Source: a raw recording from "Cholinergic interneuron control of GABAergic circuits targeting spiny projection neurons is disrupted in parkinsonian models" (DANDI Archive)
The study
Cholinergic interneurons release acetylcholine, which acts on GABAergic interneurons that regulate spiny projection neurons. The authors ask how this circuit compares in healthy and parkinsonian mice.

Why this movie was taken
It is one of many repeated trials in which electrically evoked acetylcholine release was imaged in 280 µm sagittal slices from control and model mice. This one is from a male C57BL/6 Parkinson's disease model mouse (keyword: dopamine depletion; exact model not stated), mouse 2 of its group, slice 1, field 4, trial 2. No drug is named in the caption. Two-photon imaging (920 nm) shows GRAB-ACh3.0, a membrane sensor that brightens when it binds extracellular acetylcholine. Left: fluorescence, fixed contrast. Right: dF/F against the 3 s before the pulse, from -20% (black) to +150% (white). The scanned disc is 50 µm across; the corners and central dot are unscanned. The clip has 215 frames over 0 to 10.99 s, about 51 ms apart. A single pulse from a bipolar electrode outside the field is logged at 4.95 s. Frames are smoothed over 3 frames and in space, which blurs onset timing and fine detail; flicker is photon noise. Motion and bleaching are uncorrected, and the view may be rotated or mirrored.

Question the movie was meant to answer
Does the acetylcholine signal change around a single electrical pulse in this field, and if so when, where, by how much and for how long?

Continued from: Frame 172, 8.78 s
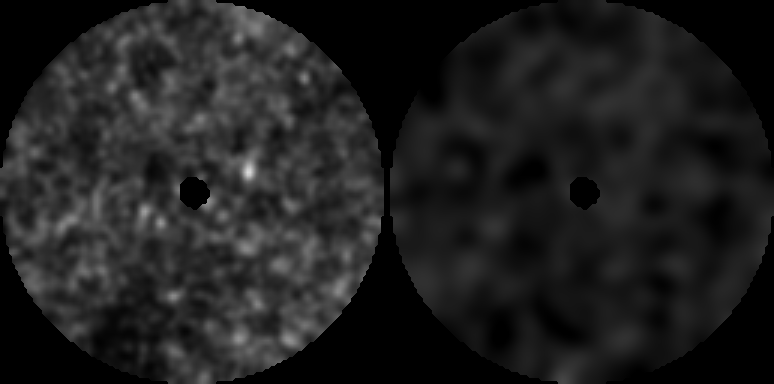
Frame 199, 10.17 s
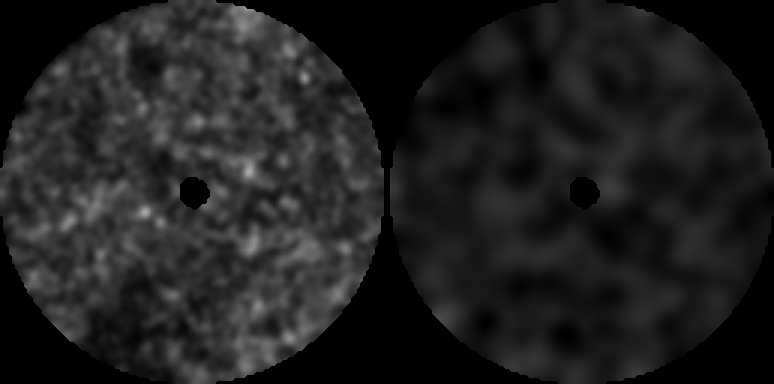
The neuropil stays at its resting acetylcholine level more than five seconds after the pulse, with no rebound or spontaneous synchronous release. dF/F remains a few percent below zero, briefly nearer 4-5% below it at about 9.5-9.9 s before easing back to about 2% by 10.2-10.3 s. That wavering rides on a slow downward drift of roughly 0.5% per second since the evoked signal ended, which suits bleaching or a small focus change better than a brief interneuron pause. The evoked response was therefore a single field-wide transient.

The most obvious local dip, beside the unscanned dot at 9.96 s, is gone by 10.17 s, as expected of noise or scan-edge error. The smaller pair of puncta is distinct again at 9.45 and 9.96 s, so its weakness at 8.78 s was probably noise. The brightest punctum dims at 10.17 s, perhaps for the same reason.

A flat baseline shows that the signal has recovered, but not that the axons' release capacity has. Vesicle pools or muscarinic autoreceptor inhibition could still be recovering, which only a second pulse would test.

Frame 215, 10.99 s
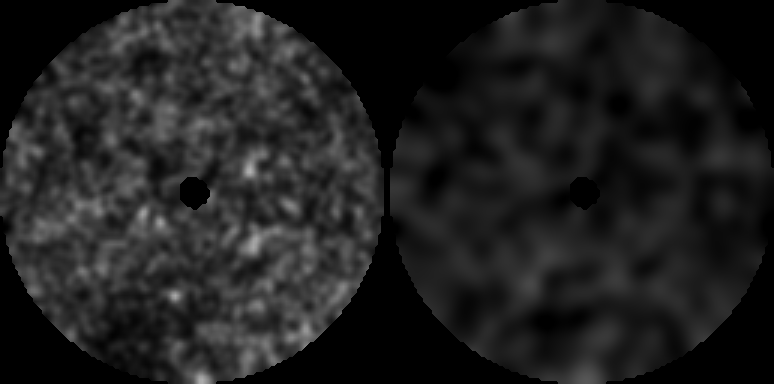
The neuropil ends the trial at its resting acetylcholine level, six seconds after the pulse, with no second release. dF/F stays about 2-3% below zero, only a little lower than just before the pulse, so slow bleaching that ran through the whole recording still explains it better than an interneuron pause. The mottling looks sharper at 10.99 s, probably because smoothing has fewer frames to average at the clip's end. The brightest punctum recovers by 10.58 s, so its dimming at 10.17 s was probably noise.

In this field, then, one pulse evoked one near-synchronous rise. It peaked about 80 ms after the logged pulse at a field mean of about 86%, with local values from near zero at the non-responding spots to almost 150%, fell to half in about 0.23 s and was largely gone within a second. These axons can therefore still release acetylcholine together in this model mouse. Whether dopamine depletion alters the release or its clearance, and how GABAergic interneurons respond, cannot be judged without enough controls and recordings from those cells.

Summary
Striatal cholinergic interneurons supply acetylcholine through dense axons, and acetylcholinesterase removes it quickly. GRAB-ACh3.0 reports transmitter reaching sensor-bearing membranes, not spiking itself. Until about 4.8 s the neuropil rested, showing only noise-like flicker on a slow decline from about 6% to 1-2% below baseline, most likely bleaching; weak or unsynchronised tonic release could go undetected. Around the 4.95 s pulse, axons across the field released acetylcholine almost together, probably because the electrode excited them directly, although recruitment through glutamatergic fibres is possible. The signal emerged at 4.88-4.93 s, an apparent lead explained by smoothing, and peaked near 5.03 s. It had fallen to just over half by 5.24 s, to about 9% by 5.65 s, and was nearly at rest by 6.01 s. Hydrolysis and diffusion probably cleared free transmitter faster than this, with sensor unbinding stretching the tail, but unbinding cannot be the only limit, because other fields read by the same sensor decay at different rates. No second release followed. The faint late deficit is close to the level just before the pulse and continues the earlier drift.

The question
Yes: acetylcholine rises once, clearly, around the pulse. The rise covers nearly the whole disc, apart from part of a sensor-poor region and a few compact gaps. It peaks about 80 ms after the logged pulse at a field mean of about 86%, roughly 75% near the centre and 90% along the margin, with spots of 130-150%. It falls to half in about 0.23 s and is largely gone within a second. Frames at 4.93-5.03 s show the rise, 5.14-5.65 s the decay and 6.01 s the recovery. The movie answers this clearly for one trial, but only partly for exact onset and local amplitudes. It cannot show an effect of dopamine depletion.

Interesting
1. The compact gaps (4.98, 5.24 s) coincide with bright resting puncta, including the brightest, whereas dim spots elsewhere respond nearly normally. They are therefore mostly non-responding fluorescence, which is fairly certain; autofluorescent granules, as in microglial lysosomes (PMC8973892), or intracellular sensor are likely sources. The soma-sized sensor-poor region also has a core that barely responds. A second emission channel, a sensor-free slice and a microglial or cell-fill marker would test this.

2. The centre rises before the margin. Scan order explains this, since control and model fields rise in the same order. The margin's excess during the fall is larger than scan delay alone would give, and one marginal sector beside the sensor-poor region halves in about 0.3 s rather than 0.2 s (5.39-5.50 s). Slower local clearance or longer release is possible, with low confidence. Repeated trials, a moved field and an acetylcholinesterase inhibitor would test it.

3. The field shows no undershoot when an interneuron pause might be expected, and the late 2-3% deficit hardly differs from the pre-pulse level. Tonic acetylcholine may be low, the sensor tail may hide a brief pause, or dopamine depletion may have weakened the inhibition that causes one, as reported for some cholinergic interneurons (PMC5897732); confidence is low. Simultaneous interneuron recordings, a muscarinic antagonist to set the sensor's zero, and no-pulse trials to measure bleaching would help, with control slices to test dopamine's role.

